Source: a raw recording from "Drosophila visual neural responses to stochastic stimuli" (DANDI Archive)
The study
The authors altered ion channel expression in single cell types of the fly motion-detection circuit and imaged the direction-selective T4 (light-edge) and T5 (dark-edge) neurons, to ask how input timing relates to speed tuning.

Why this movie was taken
It is one of many recordings, from a female labelled as a genetic control (Mi1 driver, no manipulation), for comparison with manipulated flies. Two-photon imaging (930 nm) of the optic lobe of a living fly; T4 and T5 carry GCaMP6f, brighter when calcium rises. Left: fluorescence at fixed contrast. Right: dF/F against each pixel's 25th percentile, from -100% (black) to +1176% (white), dim pixels damped. The session included random gratings, but what was shown during this clip, and when, is not stored. It covers 0 to 59.69 s in 195 frames, each averaging 4 raw frames (about 0.31 s), taking 13 Hz as the rate (a header says 3 Hz, thought an error). Only raw frames 1-780 of 12762 are included. The stored frames appear motion-corrected; 532 were shifted over 8 px and moved back, leaving black areas, so jumps, moving margins and changes near edges may be artefacts. Stripes or uniform flicker are probably stray stimulus light. Scale not recorded; orientation may be rotated or mirrored.

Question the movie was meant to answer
How does calcium in T4 and T5 neurons behave over time during a visual-stimulus session in a control fly?

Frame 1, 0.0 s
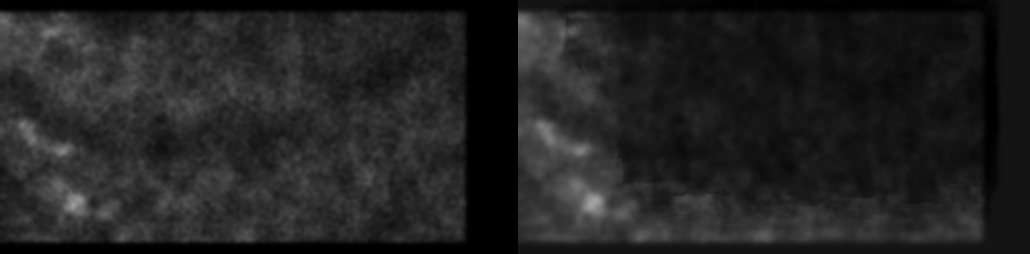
T4 and T5 neurons compute the direction of visual motion in the fly's optic lobe. T4 dendrites in the medulla compare ON signals from neighbouring points in space, carried by inputs such as Mi1, while T5 dendrites in the lobula do the same for dark edges. Both send axons to the lobula plate, where four layers each represent one motion direction. In other work, an edge moving in a cell's preferred direction depolarises it and calcium enters its neurites, which GCaMP6f reports with a decay of a few tenths of a second or longer. The wider study changes ion channels in single cell types to ask whether input timing sets speed tuning; this fly carries the Mi1 driver without a manipulation, so its circuit should show normal responses.

At the start, most of the imaged tissue gives weak, grainy signal, with no widespread calcium rise. A few neurite or terminal clusters at one side are brighter, forming a short curved band and a compact patch, probably T4/T5 processes. One frame cannot separate activity from dense indicator expression, and their high dF/F is doubtful because the same elevation follows the sharp-edged margins, where motion correction can distort the baseline.

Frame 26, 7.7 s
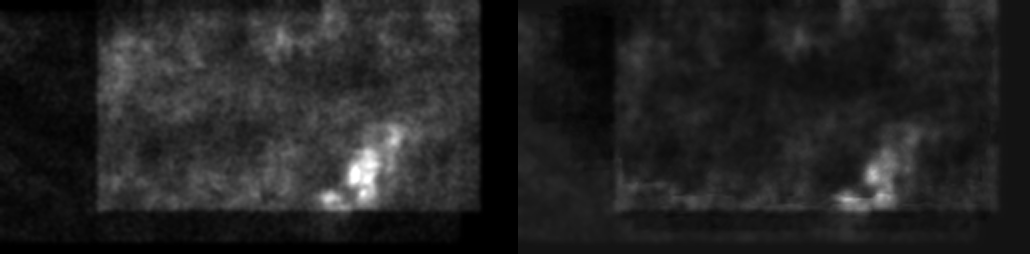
A small group of T4/T5 processes is probably having a strong calcium transient by 7.7 s. Several adjoining spots, likely terminals or neurites of neighbouring cells, form a slanting band far brighter than the tissue around it. The site is no brighter than its surroundings at 7.1 s, when only about half of the averaged frames cover it, is about twice as bright as them by 7.4 s, and rises further by 7.7 s. It keeps its place although the 7.4 s image is barely shifted and the 7.7 s image is shifted far, so misplaced tissue is unlikely. Because the surroundings stay weak, stray stimulus light is unlikely too. Retinotopic neurons would respond this locally if motion in their preferred direction crossed only their part of the visual field, but the stimulus is unknown.

The clusters bright at 0.0 s had faded by 1.2 s and stayed mostly dim. This favours transient calcium over dense indicator expression and fits GCaMP6f decay, although tissue movement could also remove them from the focal plane. A separate central group brightens weakly at 4.6 s and is already fading by 5.2 s, probably a smaller local response.

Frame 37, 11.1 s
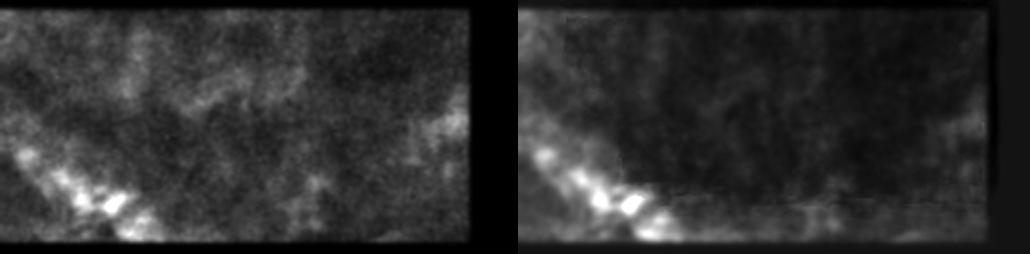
Activity probably moves outward along the slanting band of T4/T5 processes and then begins on a second row across the tissue. The processes brightest at 7.7 s dim in place, while the brightest point passes to their neighbours in the middle of the band from 8.6 to 9.5 s and to its outer end by 10.2 to 10.5 s. The margins hold nearly steady from 8.0 to 10.2 s, so this order fits retinotopic neurons driven in turn better than tissue sliding through the field, although alternate blurred images show that focus also changes. A small rounded cluster elsewhere brightens by about half between 8.3 and 9.2 s, then dims, probably a separate brief calcium rise.

By 10.8 s the near end of a second row of beaded processes, probably neighbouring terminals or neurites, is intensely bright. By 11.1 s its neighbours farther along have joined while the near end is already falling, as expected if each group's calcium clears while the next one's rises. The row's exact onset is hidden, because that tissue lay outside the sampled field until about 10.5 s, and its high dF/F is probably inflated by a baseline that includes those gaps.

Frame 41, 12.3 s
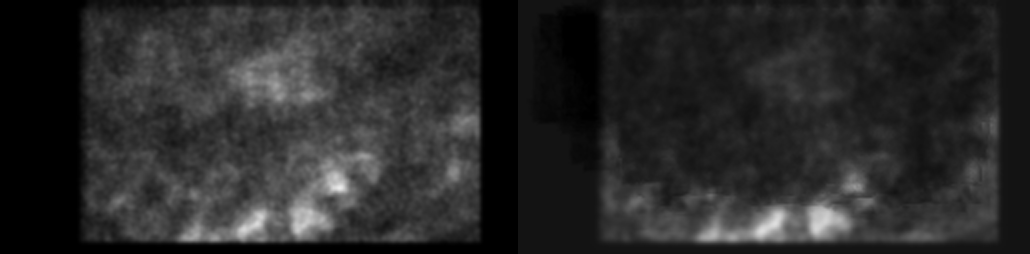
Activity passes from one group of T4/T5 processes to the next along a curved row, the clearest travelling response so far. The near end of the row peaks at 10.8 s, its middle at 11.1 s, the bottom of the curve at 11.7 s, and by 12.3 s the leading clusters have started up the opposite arm. Calcium activity therefore crosses more than half of the visible row in under 2 s, while each site loses about half of its rise in roughly 0.6 s. A bead in the first row dims in place, which favours calcium clearance there.

A fainter inner row, beyond a dark strip, brightens in the same order between 11.4 and 12.3 s. Two neuropil layers that carry the same map of visual space would do this, though the layers cannot be named here. Such a sequence would fit a moving edge or grating exciting retinotopic columns in turn, without calcium spreading between cells. Tissue texture stays aligned from image to image far more closely than the peak travels, and the path bends round the curve, so misregistration cannot explain the march, although blur at 11.4 and 12.0 s broadens it. The stimulus is unknown, but another control fly in this dataset shows a matching row filling in the same order at nearly the same time.

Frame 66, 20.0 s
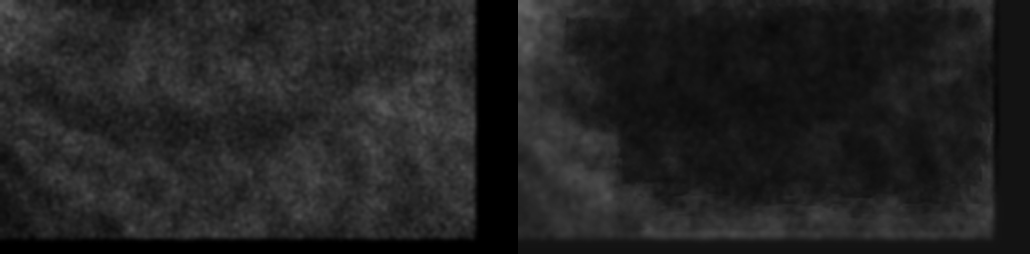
The travelling activity probably reaches the end of the row, and the imaged T4 and T5 processes then settle to low calcium. The clusters still bright at 12.3 s have faded by 12.9 s. Processes at the outer end of the same arm, dim at 12.9 s, are bright from 13.5 to 14.2 s and fading by 14.8 s. That order fits the same drive continuing along the retinotopic map, although field shifts and the nearby margin make this last step less certain. GCaMP6f can decay this fast.

From 15.7 s the whole row is sampled again, and it remains dim through 20.0 s. The tissue texture changes over this period, so some processes may also have left the focal plane.

From 16.0 s the field takes in tissue with faint curved bands separated by a darker strip, perhaps layers or bundles of neurites. They show no strong transient; their raised dF/F probably reflects a baseline containing unsampled frames. This quiet probably means no effective motion stimulus, because other control flies are also near their baseline for most of this time, but stimulus timing is not stored.

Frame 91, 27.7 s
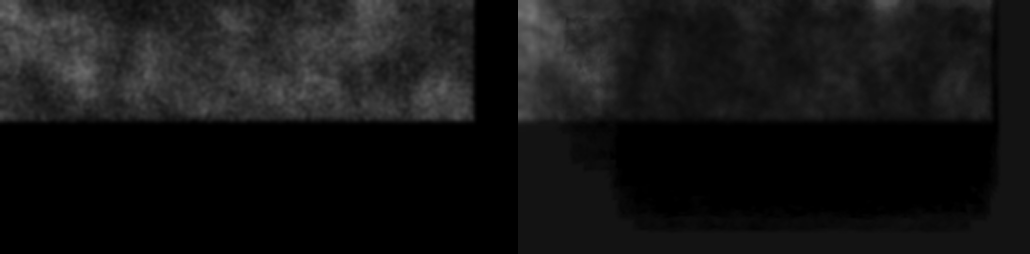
A wave of calcium activity crosses the T4/T5 rows a second time, after a separate group has already become active. By 21.2 s a meshwork of neurites or terminals beside the darker strip has brightened by more than half. It stays raised through 25.2 s before fading by 26.5 s, so sustained or repeated input is likely, because GCaMP6f would otherwise fade sooner. A small cluster next to it peaks near 21.8 s and has faded by 23.1 s.

The curved row across the strip is dim at 22.5 s. Its near end peaks at 23.1 s, its middle at 23.4 s, the bottom of the curve at 24.0 s and the opposite arm at 24.3 s, reaching the meshwork by 24.6 s. The inner row fills in the same order. This is the route taken at 10.8 to 12.6 s, as expected if motion in the same direction again excites one set of retinotopic neurons in turn. The meshwork keeps its pattern and place while the wave runs past, and the margins hold nearly steady until 23.4 s, so neither misregistration nor a general focus change easily explains it.

The row clears behind the wave, leaving a small marginal spot until 26.5 s. At 27.7 s the remaining sampled tissue is weak, but the rows and meshwork are largely unsampled after another large shift, so their state is unknown.

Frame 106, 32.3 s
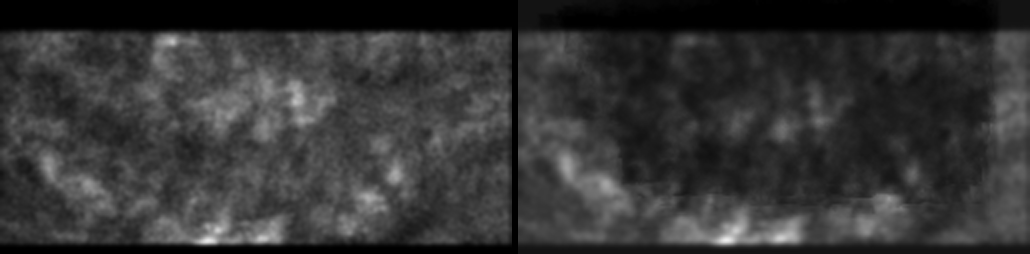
Two neighbouring groups of T4/T5 processes probably become active in sequence. One cluster brightens between 27.7 and 28.3 s, while its site stays sampled and the margins barely move, so this is among the better-supported calcium rises so far. Beside it, a broad band that is sampled but dim at 28.3 s brightens by 29.2 s and peaks around 30.2 to 30.8 s, resolving into beads that could be terminals. The first cluster is still visible at 30.2 s, so their activity overlaps. By 32.3 s the band has faded, its far end remaining clearest.

Retinotopic neighbours would respond in this order to passing motion, although the stimulus is unknown. The band keeps roughly its place despite large field shifts, which favours real tissue signal. Sharper focus at 30.2 s and blur at 31.4 s still affect its apparent strength.

The curved row of patches at 32.3 s was mostly unsampled at first, so its onset is unknown and its high dF/F is unreliable.

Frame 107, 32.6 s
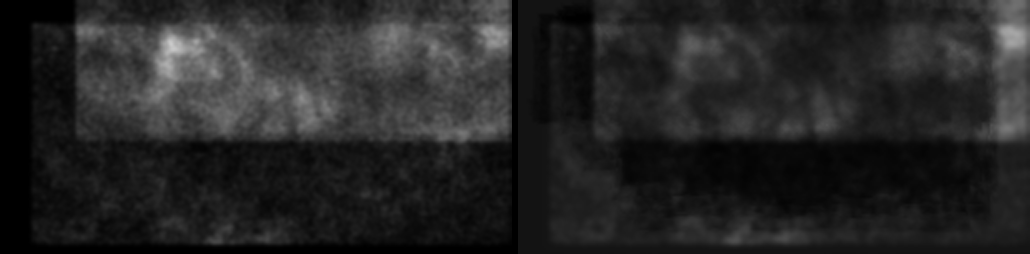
One group of T4/T5 processes may be starting a calcium rise. A small cluster already faintly visible at 32.3 s is brighter and broader by 32.6 s, with a curved row of neurites or terminals now discernible beside it. The fading band keeps roughly its place as a few weak streaks, so at least some of the tissue seems correctly aligned, which gives the rise modest support. Rapid calcium entry could produce it within about 0.3 s, but this image averages raw frames with very different shifts, so newly focused or misplaced tissue could do the same.

The curved row of patches that was bright at 32.3 s has not necessarily fallen silent: its whole region darkens together behind a straight edge, as expected if most of the averaged frames missed it. Another patch at the field margin is also brighter, but its high dF/F is unreliable there. If the cluster stays bright and then decays in place, a calcium response becomes more likely.

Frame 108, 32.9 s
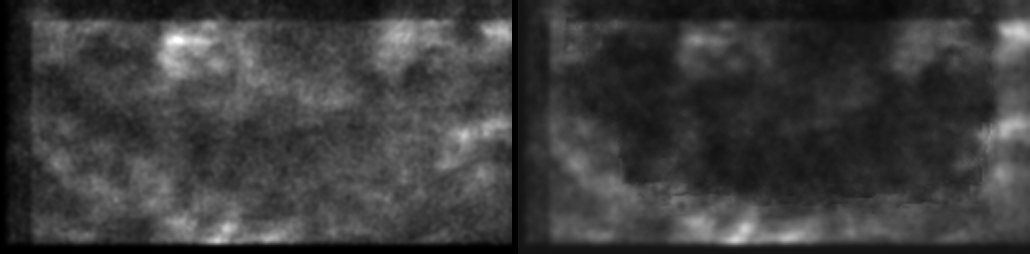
The small cluster of T4/T5 processes that brightened by 32.6 s probably still holds raised calcium, since it remains bright in the same place at 32.9 s. This modestly strengthens the case for a response, though its outline is more compact and the curved row beside it is less distinct, so focus or alignment has also changed. A second group, separated from it by dim tissue, brightens from a faint patch. It was sampled in both frames, so it may be a new calcium rise, perhaps in neurons viewing another part of the visual field. The beaded band between them has lost its last clear streaks, as expected if its calcium has been cleared.

The large brightening of the lower tissue is mostly sampling returning, not cells switching on together. The curved row seen at 32.3 s reappears there, which supports the earlier reading that it had not simply fallen silent. Bright processes at the far margin have no visible onset, and their high dF/F remains unreliable.

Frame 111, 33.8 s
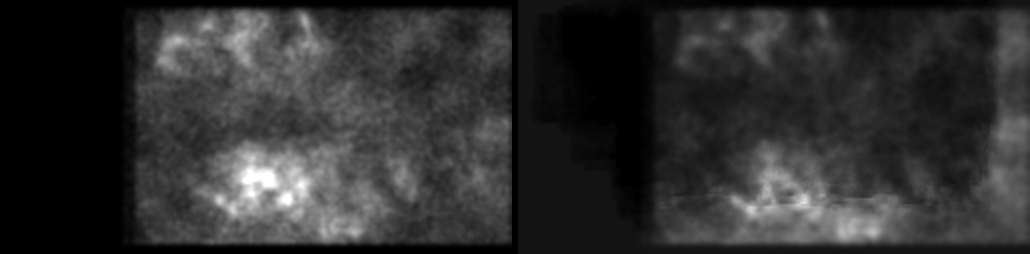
Activity sweeps through neighbouring T4/T5 processes in the reverse order to the passes at 10.8 to 12.6 s and 22.8 to 24.6 s. Two or three patches on the arm where those passes ended, dim but sampled at 32.9 s, brighten by 33.2 s. A beaded group beside them, likely terminals or neurites, becomes far brighter by 33.5 s, and by 33.8 s the peak lies still farther along while the first patches fade. The cluster noted at 32.6 s stays in place throughout, even across the large field shift at 33.8 s, so simple misregistration is unlikely, though focal change could still alter bead shape. Retinotopic neurons excited in turn by an edge or grating moving the opposite way would produce this order, without calcium passing between cells; the stimulus itself is unknown.

The earlier cluster dims in place, as expected from calcium clearance, which strengthens its reading as a response. The second group seen at 32.9 s also fades by 33.8 s. Small processes beside the earlier cluster brighten, so different groups are rising and falling at different times.

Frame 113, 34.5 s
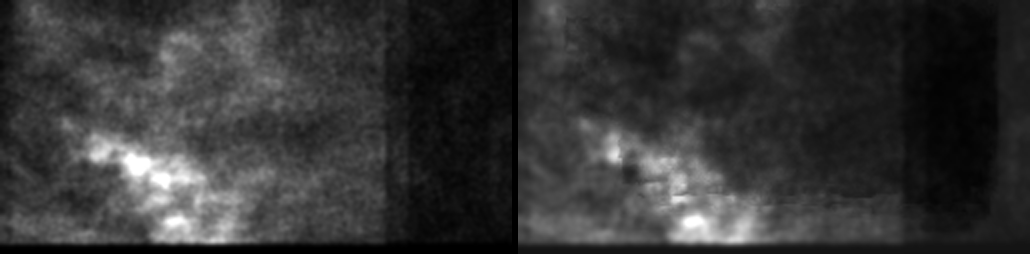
Activity continues to pass between neighbouring T4/T5 processes as a travelling group, and it does so on its own row. The clusters brightest at 33.8 s dim within about 0.3 s, while adjoining tissue that was sampled but dim becomes the brightest by 34.2 s. By 34.5 s the peak lies farther along the same slanting band, resolved into a row of beads that could be terminals, and the original site is weak. These beads lie just inside the row active at 10.8 to 12.6 s and 23.1 to 24.3 s and run parallel to it, while the earlier row's own beads stay much weaker. In other work, each T4/T5 subtype ends in one of four lobula plate layers, and adjacent layers can represent opposite directions [PMC7069908]. Two parallel rows that fill in opposite orders would fit two such layers, though the neuropil is not identified here.

Several dimmer processes across the quiet zone keep roughly their places, so misalignment of the whole field does not easily explain the movement; they also fade, from calcium clearance or loss of focus. The band's far end was barely sampled before 34.5 s, so its onset is unknown, and the large field shift and mixed averaging at 34.2 s prevent a reliable speed estimate.

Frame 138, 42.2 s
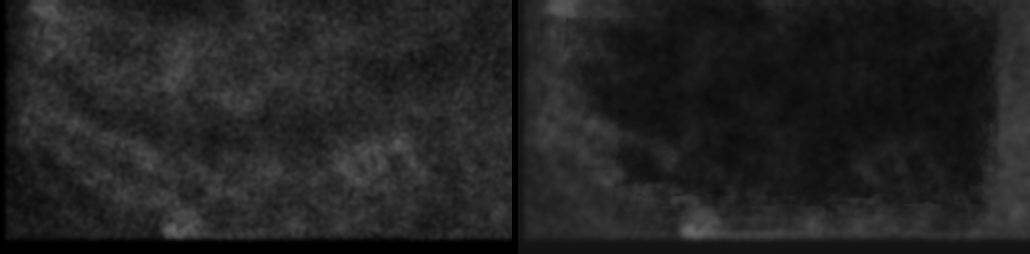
The sweep reaches the end of its row, and after two more local responses the T4/T5 processes settle back to low calcium. The slanting band's far part peaks at 34.8 to 35.1 s, its extreme end stands out last at 35.4 to 35.7 s, and the rest is weak by then although sampled. The margins hold nearly steady meanwhile, so calcium clearance is the likelier cause.

A compact, ring-like cluster across the quiet zone, perhaps terminals around an unlabelled centre, is dim at 36.0 s, more than doubles by 36.6 s and declines gradually to its starting level by about 40 s. Its pattern stays in place while the margins barely move, so calcium entry and clearance explain it better than tissue motion. Another control fly brightens a similar cluster at nearly the same time, which points to the shared stimulus. Part of the band brightens again, less strongly, at 37.5 to 37.8 s and fades by 39.7 s. This later peak suggests separate drive to neurons with another preferred direction or visual-field position, though the stimulus is unknown.

A small spot at the field margin brightens with the cluster at 36.6 s, then falls within about a second to a weak, lasting level, so a brief rise sits on resting indicator. The quiet by 42.2 s may reflect a lack of effective motion.

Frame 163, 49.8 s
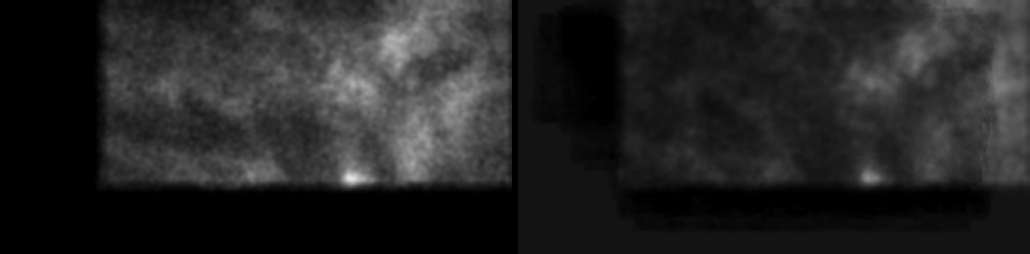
The T4/T5 processes leave the quiet state, and activity crosses their rows in the reverse direction again. The small marginal spot brightens in place at 43.4 to 43.7 s while the margins barely move, then falls back by 44.3 s, another brief calcium rise. At 45.2 s nearly all signal is lost, probably because the brain moves out of the focal plane.

By 45.5 to 45.8 s a group on the arm where the 33.2 s sweep began is bright. Two rows flanking a dark strip are brightest near their centres at 46.5 s and on the opposite arm by 47.1 s. The outer of these two follows the band used by the sweep at 33.2 to 34.8 s, and the inner one advances in step, as two retinotopic layers driven by the same motion would. Large shifts and partial sampling make the timing rough and focus may exaggerate the changes, but another control fly shows the same order at almost the same time.

After 47.4 s the row across the strip keeps a bright centre while its partner weakens. By 49.2 to 49.8 s a branching group on the arm where the sweep began, already rising at 48.6 s, has become prominent, probably neurons with another preferred direction or visual-field position. The final bright marginal spot was unsampled at 48.6 s.

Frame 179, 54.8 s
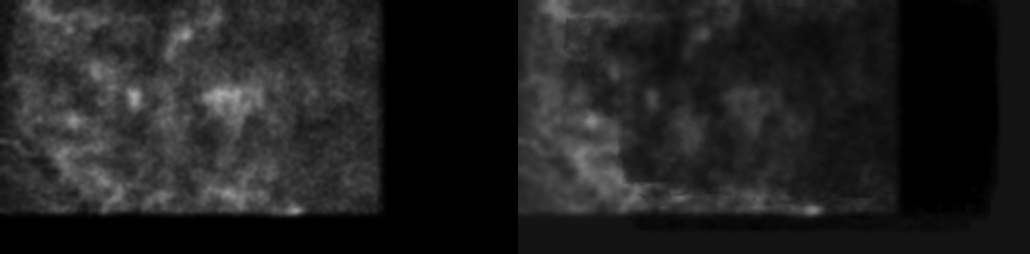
Activity among the T4/T5 processes probably shifts from the branching group to a separate population across the tissue. The branching group looks weak at 50.8 s only because that image averages in unsampled frames; it is bright again at 51.1 s and then fades gradually in place by 52.0 s, as expected from calcium clearance. The bright marginal spot from 49.8 s, unsampled at 50.8 s, reappears fainter in place at 51.4 s, which fits real processes whose calcium is falling.

A second group, sampled but dim at 51.4 s, brightens by 52.3 s. By 53.2 s it is a broad cluster of patches, probably neighbouring neurites or terminals. Part of its lower side was unsampled at 52.3 s, so the apparent spread is only partly supported. The cluster stays in place at 53.8 s, then shrinks to a central patch by 54.8 s. Calcium entry into several retinotopic neighbours, followed by uneven clearance, could produce this, though the stimulus is unknown and texture changes suggest focal drift.

The meshwork at the opposite margin was only partly sampled before 54.8 s, so its onset and high dF/F are unreliable.

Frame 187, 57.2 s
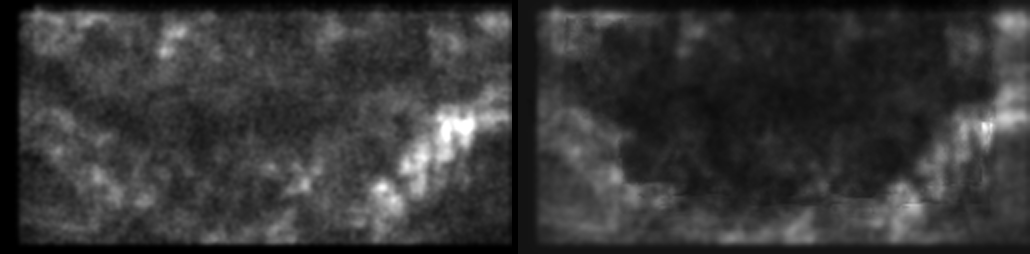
Activity probably spreads along a row of neighbouring T4/T5 processes, running outward along the arm as at 7.7 to 10.5 s and opposite to the sweep at 33 to 34.5 s. The marginal spot seen at 54.8 s proves to be the edge of a bright cluster once the adjoining tissue is sampled at 55.1 s, so the cluster's onset is unknown. A neighbour brightens by 55.7 s, and by 56.3 s a slanting band is filling in, although it was sampled and dim at 55.1 s. The first cluster shrinks in place at 56.3 s and is weak by 56.9 s, as expected from calcium clearance. By 57.2 s the band is a row of beads, probably terminals or neurites, brightest toward its far end.

Passing motion exciting retinotopic columns could explain this order, but a far focus brightens by 56.0 s, before the middle fills, so it is not a simple single front. The margins barely move from 55.1 to 56.0 s, which argues against sideways misregistration. Tissue sharpens at 56.0 s, however, and mixed shifts at 56.9 s blur the band, so focus may exaggerate the rise.

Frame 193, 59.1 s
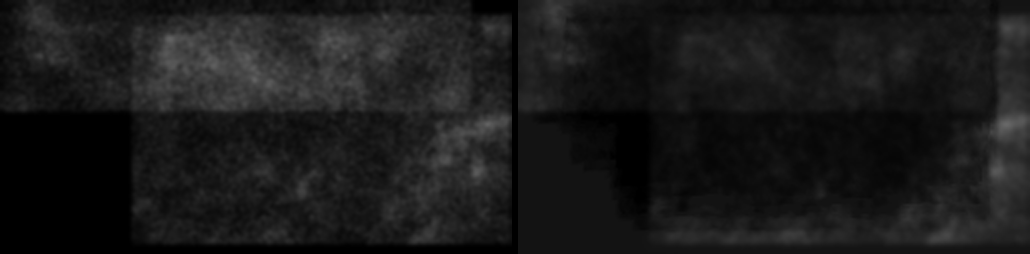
The active row of T4/T5 processes probably clears its calcium in the order it filled. The beads that brightened first, at the near end, shrink and weaken in place from 57.2 to 58.5 s, while the far end stays bright and a thin extension beyond it strengthens by 57.8 s. This supports activity passing along the row, as retinotopic neurons excited in turn by motion would show, though the stimulus is unknown. The fade continues through sharp and blurred images alike, so focus alone does not explain it; by 58.8 s only the far end and its extension stand out.

A small branching cluster across dim tissue is already raised at 57.2 s, holds that level for about a second, peaks at 58.5 s and drops by 58.8 s, while the dim tissue beside it hardly changes. It is probably a separate calcium rise, lasting one to two seconds, in neurons with another visual-field position or preferred direction.

The broad darkening at 59.1 s mostly reflects averaging with unsampled frames, so it does not show that the remaining processes fell silent.

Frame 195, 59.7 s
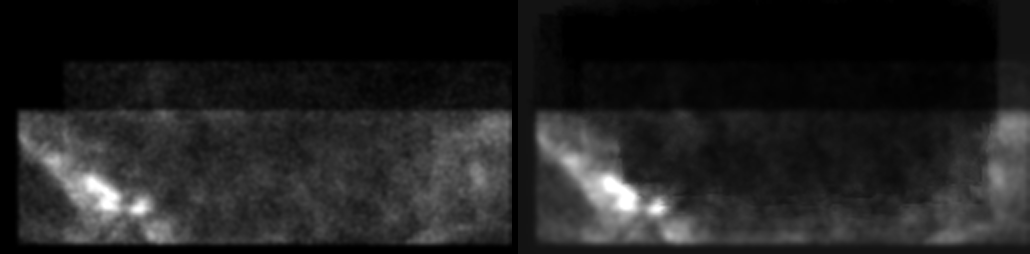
Activity probably passes along another slanting band of T4/T5 processes as the clip ends. At 59.4 s its end nearest the field margin is brightest. By 59.7 s that end no longer leads, while beads farther along, likely terminals or neurites, have become intense. The band keeps roughly its place, and the outermost bead, already faintly visible at 59.4 s in well-sampled tissue, brightens in place. Simple misplacement is therefore unlikely, and rapid calcium entry fits. This is the row, and the order, in which the passes at 10.8 and 22.8 s began, so the same set of neurons is probably being driven again by motion in the same direction.

Retinotopic neighbours excited in turn by motion could produce this order, though the stimulus is unknown. The 59.4 s image mixes different shifts and looks blurred, so sharper focus may exaggerate the rise. Most of the band was unsampled at 59.1 s, so its onset is unseen and its high dF/F is unreliable.

The central tissue stays weak, which argues against stray light and again suggests local rather than circuit-wide drive.

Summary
T4 and T5 neurons turn ordered input from neighbouring points in space into direction-selective calcium signals, T4 for light edges and T5 for dark ones. In this control fly, bursts of calcium travelled along curved rows of processes, separated by quiet. Early bright clusters faded by 1.2 s. Activity ran outward along one arm at 7.4 to 10.5 s, then along the curve from the opposite end at 10.8 to about 14 s. After quiet from about 15 to 20 s, a meshwork was active at 21.2 to 25.2 s and a second pass took the same route at 22.8 to 24.6 s. An inner row filled more slowly at 28 to 32 s. Passes at 33.2 to 35.7 s and 45.5 to 47.4 s ran in reverse, on a parallel row just inside. A ring-like cluster rose and cleared in place at 36.3 to 39.7 s. After quiet around 40 to 43 s and the 45.5 s pass, separate groups peaked at 49 to 54 s. Activity ran outward again at 55.1 to 58.8 s, and the first route restarted at 59.4 s.

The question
The movie answers this largely, apart from the stimulus. T4/T5 calcium is local and sequential: each site rises within about 0.3 to 0.6 s and loses about half its rise in a similar time, while the active zone crosses the visible row in about 2 s. The best evidence is 22.8 to 24.6 s, when a meshwork stays in place as the wave passes; 33.2 to 35.7 s, in reverse order; and 36.3 to 39.7 s, with steady margins. In three other control recordings, bursts fall near the same times (about 8, 11 to 12, 24, 34 to 35, 46 to 47 and 58 s), so these are probably locked to a shared stimulus; the 28 to 32 s and 52 to 54 s events are weak or absent there. Unsampled tissue hides many onsets and makes dF/F near the margins unreliable. Row order suggests direction selectivity but cannot prove it without the stimulus record, and the movie cannot show speed tuning or genotype effects, or separate T4 from T5.

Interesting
1. Opposite sweeps use different parallel rows (10.8 to 12.6 and 22.8 to 24.6 s on the outer one; 33.2 to 35.7 and 45.5 to 47.4 s just inside), and another control fly shows the same. These are probably neighbouring lobula plate layers for opposite directions, as in other work [PMC7069908]. Confidence is moderate. Known gratings in reversed directions, with a calcium-independent red marker, would test it; the active row should switch with direction while the marker stays steady.

2. A row across the dark strip brightens in step with sweeps in both directions, near the same place. It could hold dendrites, because in other work T4 dendrites lie in one medulla layer and T5 dendrites in one lobula layer [PMC12724164]. Confidence is low, because the neuropil is unidentified. Labelling T4 or T5 alone, with a neuropil counterstain, would test it.

3. The meshwork stays bright for about four seconds from 21.2 s, whereas sites in the rows are bright for about one second. Groups may receive sustained versus brief drive, or differ in preferred direction. Confidence is low to moderate, because focus drifts. Repeated gratings in several directions, with volumetric imaging, would separate these. The quiet periods themselves recur in other controls, so a pause in stimulation explains them better than this fly's behavioural state.

